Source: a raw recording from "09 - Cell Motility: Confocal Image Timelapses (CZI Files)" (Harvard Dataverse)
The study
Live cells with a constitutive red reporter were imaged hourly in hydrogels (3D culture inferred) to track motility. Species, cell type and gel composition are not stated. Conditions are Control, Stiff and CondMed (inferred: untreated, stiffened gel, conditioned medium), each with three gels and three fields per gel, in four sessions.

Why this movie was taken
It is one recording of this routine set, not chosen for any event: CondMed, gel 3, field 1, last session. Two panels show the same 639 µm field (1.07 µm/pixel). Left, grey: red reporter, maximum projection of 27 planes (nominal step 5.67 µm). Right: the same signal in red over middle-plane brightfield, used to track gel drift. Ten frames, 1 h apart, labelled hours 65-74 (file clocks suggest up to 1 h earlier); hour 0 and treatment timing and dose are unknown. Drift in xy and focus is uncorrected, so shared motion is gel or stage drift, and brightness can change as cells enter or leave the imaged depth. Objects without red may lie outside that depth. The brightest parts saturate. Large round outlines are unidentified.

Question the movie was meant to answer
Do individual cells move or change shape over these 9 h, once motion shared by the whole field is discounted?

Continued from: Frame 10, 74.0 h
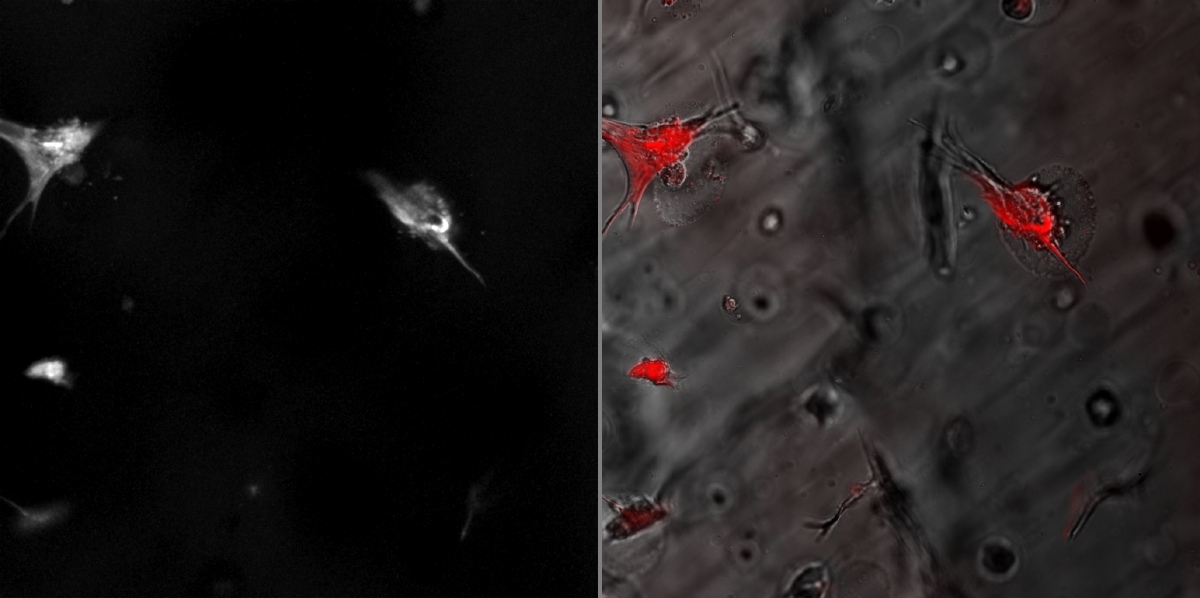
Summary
Spread cells in a gel usually advance when protrusions find grip, actomyosin pulls the body forward and the rear lets go. Here the cells repeatedly did the first step, and whole bodies did not clearly follow. From 65 to 67 h the whole field drifted together; afterwards the gel was nearly still, making cell-driven change easier to see. The central cell lost a fan of fine processes beside its tail between 66 and 68 h, keeping one that carried reporter as a side branch at 68 h; the older tail branch was withdrawn by 69 h. The tail shortened at 70 h, then reached about 25 µm farther at 71 h and 9 µm more at 72 h. It stalled and brightened at 73 h and shortened by about 10 µm at 74 h, when a process across the round outline was also reduced to a stub. Meanwhile the end of the body at the tail's root drew in by about 20 µm from 67 to 74 h, and reporter there formed a rim around a reporter-poor oval by 69 h. The compact cell's thin processes moved in and out of the brightfield plane, but reporter entering its lower process at 70 h and leaving by 72 h shows some true change. The left-edge cell brought two lower arms together into a fork by 66 h and kept it, while the outer branch slowly lengthened by roughly 10-15 µm from 68 h until it met the field edge. Adhesion and contractile force were not measured.

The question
Individual cells changed shape, and none clearly migrated as a whole. The movie answers partly. Between 65 and 67 h, cells moved with the reporter-negative spheres, so that displacement is shared drift. The strongest evidence for shape change is the central cell's tail: short at 70 h, long at 72 h, shorter at 74 h, seen in both reporter and brightfield while spheres held position. The same cell's tail-side end retreated by about 20 µm and its reporter shifted about 12 µm toward the long process, while flank landmarks at the opposite end stayed within a few micrometres; this could be one-ended contraction or the start of travel. The compact cell's body stayed within about 1 µm after drift ended. Movement in depth and cells cut by the field edge remain unresolved: two edge cells dimmed by half or more between 65 and 68 h, and a branched cell gained reporter from 70 h, as objects crossing the imaged depth would. Early drift and a late rise in background also occur in a control field and another conditioned-medium field, so neither is a response to treatment. One field cannot attribute the cells' behaviour to conditioned medium.

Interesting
1. The central cell's tail reaches outward while the body end that bears it retreats. Its shaft is bright when short (70, 74 h) and dim just after lengthening (71-72 h), but at 73 h it is both long and bright, so filling may lag behind the tip. I am confident of the retreat, less of the mechanism. Minute-scale 3D imaging with membrane and actin markers, with and without myosin inhibition, would test it.

2. The reporter-poor oval persists from 69 h near the tail's root, and its rim becomes a crescent by 72 h. It could be a nucleus, a vacuole or a fold in the projected cell. I am confident it persists but unsure what it is. Nuclear and endolysosomal dyes, viewed in single planes, would distinguish these.

3. Reporter-positive specks lie beside the left-edge and central cells, near their granule-rimmed outlines. They could be shed cell fragments, released vesicles or old debris; confidence is low. Membrane labelling, a viability dye and earlier imaging would show whether cells release them, and matrix labelling whether the outlines are cavities.

